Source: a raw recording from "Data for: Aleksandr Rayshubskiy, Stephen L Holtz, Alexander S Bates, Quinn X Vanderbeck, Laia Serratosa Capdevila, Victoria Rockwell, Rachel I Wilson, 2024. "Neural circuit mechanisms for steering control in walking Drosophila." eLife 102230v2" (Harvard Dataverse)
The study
The authors investigate neural circuits for steering in walking Drosophila. This part of the deposit holds 177 two-photon trials of the central complex, from four experimental and four control flies. File labels suggest pump puffs (presumably ATP) meant to activate P-EN1 neurons through the ATP-gated channel P2X2.

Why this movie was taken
It is one control trial, inferred to carry P2X2 without the P-EN1 driver, in a living fly probably tethered on a ball. Top: green is inferred GCaMP6f (calcium) in E-PG compass neurons; magenta is the red detector, source unknown. Bottom: green dF/F of the same field, black-red-yellow-white for 0 to 1.0, relative to each pixel's 20th percentile. 250 frames, 0.2421 s each, cover 60.5 s. Inferred puffs: 7.2, 20.4, 28.4, 32.9, 36.4, 44.3, 52.2 s; substance, dose and site are unrecorded. Each frame averages 3 volumes of 16 planes (nominal step 6 µm), so depths overlap. Smoothed, no motion correction: brain movement can change dF/F, and in dim recordings such as this fly's, scattered mottling is mostly noise. Neuropil, orientation and pixel scale are unknown; walking is not shown.

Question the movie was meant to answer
Does the green signal change over the trial, where, and with any relation to the puffs, in a fly without the P-EN1 driver?

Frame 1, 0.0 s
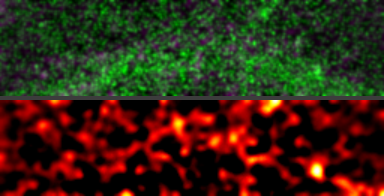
The E-PG compass neurons are near rest or only weakly active, and this frame cannot yet tell those apart. In other work, these cells tile the ellipsoid body and project to the protocerebral bridge, and together they carry one localised bump of activity (seen as repeated peaks in the bridge) that encodes heading. P-EN1 neurons receive E-PG input in the bridge, combine it with turning signals and return it to the ellipsoid body shifted by one step, so the bump rotates as the fly turns. ATP puffed onto P-EN1 cells carrying P2X2 would open that cation channel, depolarise them and push the bump to a new heading. This fly should lack the P-EN1 driver, so puffs should not move the compass through P2X2; any response would point to pressure, brain movement, leaky expression or native purinergic signalling.

Before the first inferred puff, GCaMP fluorescence forms a broad, shallow arch, probably E-PG neuropil, though which one is uncertain. Calcium relative to baseline is scattered, without a clear bump. The strongest compact spot lies on one flank of the arch, where raw GCaMP is also brighter, so it may be local E-PG activity, but in so dim a recording a single frame cannot exclude noise.

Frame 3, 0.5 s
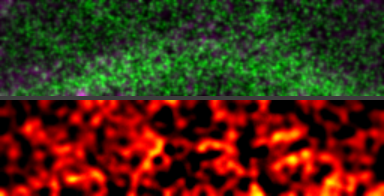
The E-PG population shows no resolved change in activity over this half second, well before the first inferred puff. The compact calcium spot on the arch's flank is gone by the next frame, 0.24 s later, and no neighbouring spot takes over as a bump shifting along the neuropil would. In other work, the E-PG bump persists even when a fly stands still, and GCaMP6f signals usually outlast a single frame at this rate, so I now read that spot as probably noise rather than local E-PG activity.

The arch's GCaMP fluorescence climbs by roughly a tenth between 0.0 and 0.5 s, which makes the relative signal look higher and patchier. Other flies in this deposit, with and without the driver, often begin a trial with a similarly dim first frame, so this is more likely the recording settling than E-PG cells becoming active. The tissue also starts sliding inward, away from the small outlying GCaMP patch, which brightens the inner side and flanks without any calcium entry.

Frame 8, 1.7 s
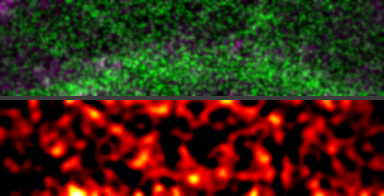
The brain is still settling at the start of the trial, and the E-PG population shows no resolved bump of activity. Between 0.0 and 1.7 s all the visible tissue slides inward, away from the small outlying patch, by about a tenth of the arch's thickness, and the red detector's structures move with it. On the arch, the strongest calcium spot lasts a single frame at 0.7 s. By 1.7 s the high patches sit elsewhere, including one where a flank meets the field edge, as inward-moving tissue would produce, and they do not pass through neighbouring positions as a rotating heading bump should.

The small GCaMP-bright patch, lying on the side of the arch away from its flanks, recurs throughout, so it is probably real labelled tissue, perhaps a neurite seen partly end-on. Its signal relative to baseline rises at 1.2 s, persists in part at 1.5 s and has faded by 1.7 s. That could be a brief calcium transient, but so small and dim a structure varies this much from photon noise alone. Either way, it precedes the first inferred puff.

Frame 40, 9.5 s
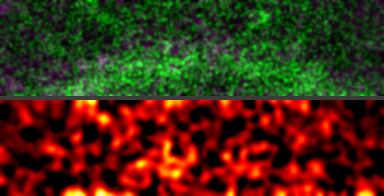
The E-PG population shows no resolved response to the first inferred puff at 7.2 s. In P-EN1 cells carrying P2X2, ATP should open the channel and depolarise them within a fraction of a second, and GCaMP6f would report a resulting E-PG change within a few frames. Yet at 8.3 s, about a second after the puff, calcium is as scattered as at 6.8 s, with no bump appearing or moving along the arch.

By 9.5 s calcium is modestly higher, with a cluster near the arch's middle. A similar cluster there at 4.4 s preceded any puff, and the rise also extends off the arch, so noise or a small brain movement or brightness shift is likelier than a delayed E-PG response. This is the expected control result, but weak evidence, because a small bump could hide in this noise and ATP delivery is unverified.

The small patch apart from the arch stays GCaMP-bright on both sides of the puff, supporting real labelled tissue.

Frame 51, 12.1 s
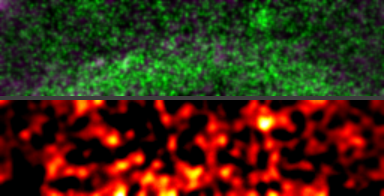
The E-PG population still shows no resolved heading bump, now up to about 5 s after the first inferred puff. The mid-arch calcium cluster at 9.5 s is gone by 10.0 s, so it was probably noise rather than a delayed, sustained response. Isolated peaks then appear in unconnected places, including a pair along the arch's outer edge at 10.7 s. By 12.1 s elevated patches follow the arch's inner side somewhat better, but the neuropil's own brightness stays within a few per cent of its average, so there is no sign of a general E-PG rise.

The small GCaMP-bright patch apart from the arch reads high in several frames from 10.4 s, drops at 11.7 s and peaks at 12.1 s, then is ordinary again one frame later. Each excursion is independent of the next, whereas GCaMP6f should carry a real transient across neighbouring frames, so photon noise in a small structure explains them better than intermittent firing. It fluctuated likewise before any puff, and P2X2 opens within a fraction of a second, so a puff-driven cause is unlikely.

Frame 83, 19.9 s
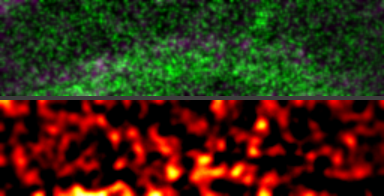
The E-PG population again forms no resolved heading bump during this puff-free stretch, which serves as the baseline for the second inferred puff at 20.4 s. The calcium pattern of 12.1 s has broken up by 14.8 s, so it was not a sustained bump. Peaks off the arch at 14.8, 16.0 and 18.7 s are as strong as many on it, which still points mostly to noise.

By 19.9 s calcium appears higher mid-arch and along one flank at the field edge, where raw GCaMP is also brighter. The tissue is then at its most inward position so far, and sliding a bright arch toward that edge should raise exactly this margin. The neuropil itself is no brighter than average at that moment, so brain position is a better explanation than E-PG activity. It precedes the second puff, so it is no puff response.

The small patch apart from the arch falls from its 12.1 s reading and scatters up and down to 19.9 s without a sustained level, as noise in dim tissue would.

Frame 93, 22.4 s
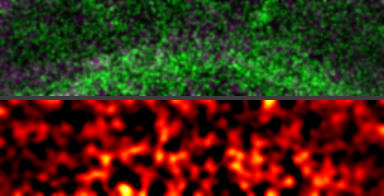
The brain shifts, but the E-PG population shows no resolved response around the second inferred puff at 20.4 s, as expected without the driver. Between 19.9 and about 21 s all the tissue slides outward, toward the small patch, by about a fifteenth of the arch's thickness. The slide starts close to the puff, slightly before it by the logged time, so a pressure artefact is possible but unproven. It explains why the flank's edge cluster at 19.9 s breaks up by 20.4 s. Mid-arch calcium peaks recur until 21.6 s without stepping along the neuropil as a rotating bump would. By 22.4 s moderate signal follows both sides of the arch, much as a continuing outward slide would produce. Once the shift is allowed for, the neuropil's brightness changes by only a few per cent.

The small patch looks brighter and wider at 20.7 s and again at 21.1 s, then fades, but with its position followed its brightness stays within its usual scatter. The shape change fits movement and noise better than calcium entry.

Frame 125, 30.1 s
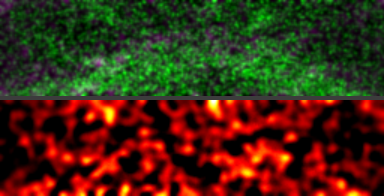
The E-PG population shows no resolved response to the third inferred puff at 28.4 s. At 28.9 s, when P2X2-driven depolarisation should already be under way, calcium is scattered apart from one compact mid-arch peak. By 30.1 s that peak is gone and a moderate cluster lies on the neighbouring part of the arch. Two snapshots cannot establish a moving bump, and stronger changes came before this puff.

Those earlier changes follow the brain's position. At 23.6 s signal rises along the arch's outer margin, at 25.0 s both flanks rise at the field edge, and at 26.2 s patches follow much of the arch, then break up by 27.5 s. The tissue is farthest outward near 25 s and has largely returned by 27.5 s, so margins light up as the bright arch moves over darker ground. With movement allowed for, the arch is at most a few per cent brighter, leaving little room for distributed E-PG activity.

The small patch looks like an oblique streak at 25.0 and 26.2 s, then shortens again. A rounded GCaMP-bright end with a thin tail toward the arch is present throughout, so it is probably a neurite, and noise decides how much of the tail shows in each frame.

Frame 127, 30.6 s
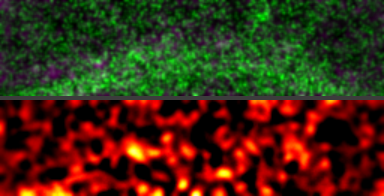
The E-PG population still forms no resolved heading bump, about 2 s after the third inferred puff. The moderate calcium cluster at 30.1 s breaks up by 30.4 s, and at 30.6 s the strongest peak on the arch lies across the midline, without a clear passage through the positions between. A rotating bump should step through neighbouring E-PG territories, so noise remains the better reading.

The most striking change is in the small patch apart from the arch. At 30.4 s it looks like an oblique streak reaching toward the arch, high relative to baseline and visible in raw GCaMP, then becomes compact again by 30.6 s. A neurite connecting with the arch would fit the streak. Its signal falls to near baseline within one frame, faster than GCaMP6f usually decays, which argues against a calcium transient. The tissue's position in the field does not change between these frames and the rounded end of the patch does not brighten, so photon noise along a dim neurite is likelier than a brain shift, and nothing ties it to the puff.

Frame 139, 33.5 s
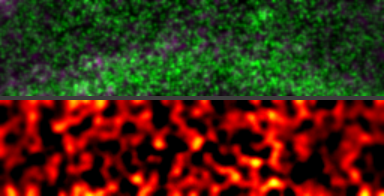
The E-PG population shows no resolved response to the fourth inferred puff at 32.9 s, although only about 0.6 s has passed, enough for P2X2 to open but early for a slower GCaMP6f signal to peak. At 33.0 s a compact mid-arch calcium peak appears, only about 0.1 s after the puff, and by 33.5 s it has shrunk to a weaker spot nearby. Peaks of similar strength occurred before the puff, so noise explains it well.

At 33.5 s the strongest signals lie on the arch's shoulder nearest the small patch, where raw GCaMP is also fairly bright. That shoulder also had peaks at 31.1, 32.1 and 32.6 s, so weak, intermittent E-PG activity there is possible, but it began before the puff and does not step along the arch as a rotating bump should.

The small patch is high at 31.1 s, dims by 32.1 s, and is faint at 33.0 s before returning as a compact GCaMP spot. Its swings match the photon noise expected of so small a structure, and similar fading came before the puff, so a puff effect is unlikely.

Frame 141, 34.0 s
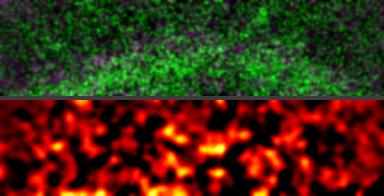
The E-PG population still forms no clear heading bump about 1.1 s after the fourth inferred puff, by which time a strong P2X2-driven change should have reached GCaMP6f. The shoulder peaks of 33.5 s are replaced by differently placed, moderate patches at 34.0 s, weakening the case for sustained E-PG activity there.

Calcium instead appears to rise mid-arch. Two compact peaks are seen there at 33.8 s and two lie close by at 34.0 s, the outer one broader and stronger. The arch looks narrower at 33.8 s and fuller at 34.0 s, but the tissue hardly moves between the two frames and the middle of the arch as a whole does not brighten. Scattered photon noise therefore explains the peaks better than a brain shift or a local group of active E-PG cells, and similar mid-arch clusters occurred before any puff.

The small patch seems to stretch toward the arch at 33.8 s, then becomes a faint GCaMP spot near its baseline, giving no sign of a lasting puff response.

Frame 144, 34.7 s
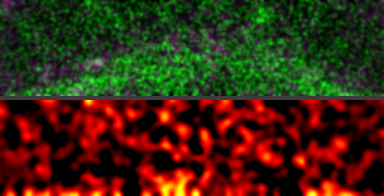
The E-PG population still shows no resolved heading bump, now 1.8 s after the fourth inferred puff. The mid-arch calcium peaks of 34.0 s remain in similar positions at 34.3 s, fade by 34.5 s and are gone by 34.7 s. Persisting for several frames, they could be brief, weak E-PG activity, but they do not step along the neuropil as a rotating bump would.

Calcium is instead high at 34.7 s on the arch's inner side and toward its flanks, all along the field edge. Signal there was strong at 34.0 s, nearly absent at 34.3 s and back in part at 34.5 s, too abrupt for GCaMP6f to reflect sustained activity. Tissue moving across the edge or noise fits better, yet a spot seen by both detectors at one shoulder barely shifts, so any movement is probably small or in depth.

The small patch becomes more compact and GCaMP-bright, but rises little above its baseline, supporting labelled tissue rather than a strong puff-driven transient.

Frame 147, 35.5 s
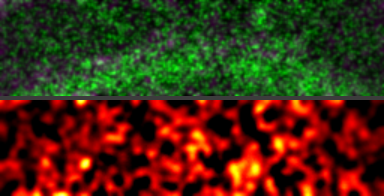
The E-PG population still shows no sustained heading bump, now 2.6 s after the fourth inferred puff and 0.9 s before the fifth. The calcium rise along the field edge at 34.7 s shifts partly toward the flank away from the small patch at 35.0 s, then mostly breaks up by 35.2 s, which again suits noise or brain movement.

By 35.5 s a broader, stronger cluster appears on the half of the arch nearer the small patch, where raw GCaMP is also bright. Only moderate signal lay near there at 35.2 s, so this could be the start of local E-PG activity, but it needs to persist. It arises too late to suggest a direct P2X2 effect, and if it outlasts the fifth puff, it cannot be credited to that puff.

The small patch turns compact and GCaMP-bright with an oblique tail at 35.2 s, then dims by the next frame, faster than GCaMP6f usually decays. That again favours movement or noise over a calcium transient.

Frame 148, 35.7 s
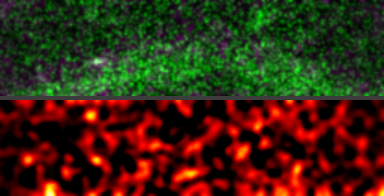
The E-PG population again fails to sustain local activity, so it approaches the fifth inferred puff, about 0.7 s away, without a resolved heading bump. The calcium cluster on the half of the arch nearer the small patch, which at 35.5 s might have been the start of local activity, has collapsed by 35.7 s to weak signal, with a smaller peak toward the outer margin. GCaMP6f usually decays over several such frames, so noise or a brief brain shift now fits better. An elongated mid-arch peak and a spot at the far flank's edge appear instead, without the stepwise passage expected of a rotating bump.

The small patch regains GCaMP signal and an oblique tail, but is only moderately above its baseline, consistent with labelled tissue moving in depth. At the opposite shoulder, the spot seen by both detectors brightens in both, so its rise need not be calcium; autofluorescence or movement could explain it.

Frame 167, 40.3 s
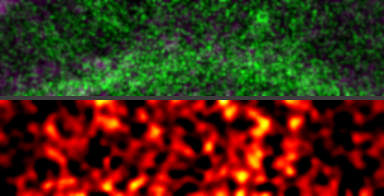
The E-PG population shows no clear, lasting response to the fifth inferred puff at 36.4 s. The best candidate comes at 37.2 s, when GCaMP6f should be reporting any P2X2-driven change: calcium appears higher mid-arch and on the half nearer the small patch, but only by a few per cent on that half and not at all mid-arch once brightness is averaged across the neuropil. By 37.9 s only mid-arch peaks remain strong, and by 38.9 s they have mostly broken up. Similar mid-arch clusters preceded puffs, and nothing steps along the arch as a rotating bump would.

At 39.6 and 40.3 s a peak appears on the arch half nearer the small patch, where raw GCaMP is also brighter. These are separate single-frame excursions rather than one sustained rise, so they add little to the case for local E-PG activity, and they come over 3 s after the puff, too late for direct channel opening. By 40.3 s elevated signal also runs across the arch and off it to the small patch, as scattered noise or a change in depth could produce.

The small patch was already an oblique streak at 36.4 s, as it had been without a puff, and is compact again by 40.3 s.

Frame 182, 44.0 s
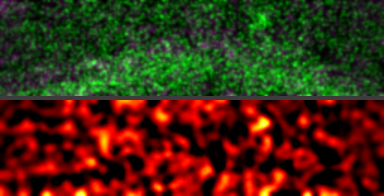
The E-PG population again forms no resolved heading bump before the sixth inferred puff at 44.3 s. The peak on the arch half nearer the small patch shrinks to a small spot by 40.8 s and is lost by 42.3 s.

At 41.5 s calcium rises strongly on the far flank at the field edge, where raw GCaMP is also brighter. The tissue has by then drifted inward again, close to its position at 19.9 s, when the same edge lit up. One spot remains at 42.3 s and fades by 42.8 s as the tissue eases back, without advancing along the arch. Bright neuropil pressed toward the edge therefore explains this rise better than E-PG activity. At 42.8 and 43.2 s moderate signal lies mid-arch and toward the small patch while tissue beyond the arch is quieter, but the arch as a whole is no brighter than its average, so this does not support distributed activity.

The small patch fades, returns, stretches toward the arch at 43.2 s, and is compact and high by 44.0 s. That high level precedes the puff, so its persistence would not be a response.

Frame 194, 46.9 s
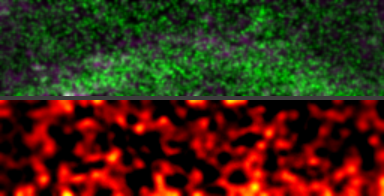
The E-PG population shows no sustained heading bump after the sixth inferred puff at 44.3 s, while the brain itself begins to move. At 44.9 s, when P2X2-driven depolarisation should be reaching GCaMP6f, a narrow band of raised signal runs down the arch half nearer the small patch, but neither that half nor the middle of the arch is brighter overall. At 45.4 s the peak lies farther out on that flank, by 45.9 s the strongest signals are back toward mid-arch, and by 46.4 s they have mostly broken up. Peaks that reverse and average out to nothing look like noise rather than E-PG cells driven in sequence.

From just before the puff the tissue drifts slowly outward, toward the small patch, and after 45.9 s it moves faster, reaching about a tenth of the arch's thickness from its pre-puff place by 46.9 s. The drift's onset before the puff makes the puff an uncertain cause.

The small patch falls from its pre-puff high, stays compact at 45.4 s, fades by 46.4 s, then reappears as an oblique streak only moderately above baseline, giving no sign of a puff-driven rise.

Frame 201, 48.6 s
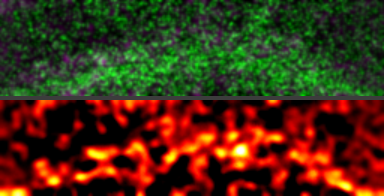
The brain slides outward, carrying the E-PG neuropil with it, and this produces the most coherent pattern so far: raised signal relative to baseline along much of the arch in all three frames from 48.1 to 48.6 s. Since 46.9 s all the visible tissue has moved toward the small patch by about a tenth of the arch's thickness. GCaMP tissue and the structures seen by the red detector move together, which a calcium change could not do.

The geometry agrees. By 48.6 s signal is high along the arch's outer margin and where both flanks meet the field edge, but low beneath its middle, as bright neuropil moves onto ground that was dark during the baseline. The interior of the arch, where a small slide hardly alters brightness, stays near its usual level, so the pattern is no evidence for broad E-PG activity and there is no heading bump. The strongest spot, on the half nearer the small patch, lasts one frame and follows bright spots on the opposite flank at 48.4 s without stepping between them. Beginning nearly 4 s after the sixth puff, none of this suggests direct P2X2 opening.

The small patch sends a thin streak toward the arch at 47.6 s and shifts outward with everything else.

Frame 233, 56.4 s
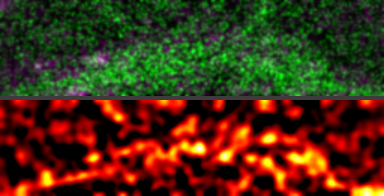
The brain stays displaced, so the E-PG neuropil keeps its bright outline in the calcium signal, but it forms no single heading bump and shows no clear response to the seventh inferred puff at 52.2 s. The tissue is farthest outward near 50 s, about a quarter of the arch's thickness from where it lay at 20 s. The small patch and the shoulder spot seen by both detectors have moved the same way. The outline is strongest at 49.8 and 51.3 s and remains to 56.4 s because the displacement does; once the arch is followed as it moves, most of the pattern vanishes.

What remains is small. The middle of the arch brightens gradually by several per cent from about 50 s, peaks near 52.8 s and is gone by 54 s. It begins before the puff and has no sharp onset after it, so tissue moving in depth or weak E-PG activity are both likelier than P2X2 opening. Signal favours the shoulder half at 53.7 s and is weaker at 55.2 s, without stepping along the neuropil.

The small patch's high signal from 52.5 to 55.2 s lies where its bright end has moved onto darker ground beside the field edge. Its own brightness does not rise, so no puff effect is needed.

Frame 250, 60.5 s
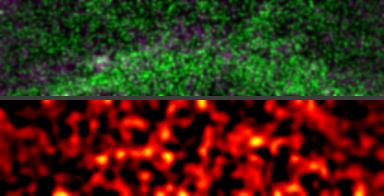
The brain slides back, and the arch-shaped signal fades with it, ending the trial without a clear E-PG heading bump. Signal keeps following the arch through 58.3 s, on average a little stronger on the half with the two-detector shoulder spot, then breaks up by 59.0 s. Over the same time the tissue returns inward by roughly a twelfth of the arch's thickness, so the outline disappears as the neuropil moves back toward its baseline place. Repetition over nearly 2 s therefore reflects lasting displacement and is not evidence of sustained E-PG activity.

A mid-arch peak at 59.0 s recurs at 59.8 s as a larger cluster slightly nearer the small patch, and a smaller one lies farther that way at 60.5 s. This resembles a drifting bump, but three isolated positions amid similar peaks cannot establish one, and the frames between show no connected passage.

The small patch still alternates between compact and streaked without a large calcium rise. Overall, E-PG calcium shows no consistent relation to the puffs, as expected without the driver, though a very small effect, or one outside the visible part of the neuropil, could be missed.

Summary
E-PG neurons normally carry a localised calcium bump that encodes heading. In other work, P-EN neurons return E-PG signals to neighbouring sectors of the ellipsoid body, rotating the bump as the fly turns [PMC5440168]. ATP acting on P2X2 in P-EN1 cells should force such a shift, but this control fly should lack the driver.

Here GCaMP outlined a shallow arch, probably E-PG neuropil, throughout the trial without a resolved bump. Once the arch is followed as it moves, its overall brightness varies by only about 2%, and its parts fluctuate independently from frame to frame, like photon noise. In other control flies of this deposit, the same tissue shows bumps that double or more in brightness, often for a second or longer.

The clearest event is brain movement. The tissue slid inward in the first 2 s, outward from about 20 to 25 s, inward again by 41 s, then outward by about a quarter of the arch's thickness, reaching its extreme near 50 s, and partly back by 60 s. The signal that seemed to follow the arch from 48.1 to 58.3 s comes from that displacement, as do the flank rises at 19.9 and 41.5 s. A small labelled patch beside the arch moved with the rest.

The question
Largely answered. The green signal changes mainly at the arch's margins, where movement explains it, and elsewhere as noise. Averaged over the seven puffs, the arch's brightness changed by less than 1% in the following 1.5 s, no more than at random times. In a fly with the driver from the same deposit, E-PG signal at one place roughly doubled or more within about a second of each puff. The candidates at 37.2 and 44.9 s vanish on averaging. The patch's rises at 20.7 and 52.5 s are not rises in its own brightness. This fits a control. A rise of about 10% over a quarter of the visible arch for 1.5 s would have been detected; a smaller one, or a bump in neuropil outside the field, would not. ATP delivery remains unverified, so silence cannot by itself prove the channel was absent.

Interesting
1. Brain movement may be partly linked to puffs. An outward slide began close to the 20.4 s puff, but the other puffs gave no consistent shift, and the large slide sped up over a second after the 44.3 s puff, having begun before it. Spontaneous movement, perhaps with walking, is as likely. Confidence that movement occurred is high; in a cause, low. Aligning it with ball movement and with sham puffs would separate these.

2. The middle of the arch brightened by several per cent between about 50 and 54 s even after following its movement. It began before the 52.2 s puff and coincided with the greatest displacement, so a change in depth is likely and weak E-PG activity possible. Confidence that it is neural is low. Repeating with a calcium-insensitive fluorophore would test it.

3. This fly's visible E-PG neuropil lacks the bump seen in other controls. The bump may lie outside the field, or the indicator or the cells may be weak. Imaging the whole neuropil while turning a visual cue would tell these apart.

4. The small patch has a rounded GCaMP-bright end and a thin tail running to the arch, present all through the trial. I am fairly confident it is a labelled neurite, possibly seen partly end-on; its frame-to-frame flicker is no more than noise. A high-resolution stack would trace it. A shoulder spot seen by both detectors may be autofluorescent tissue such as trachea or glia; emission spectra would help identify it.

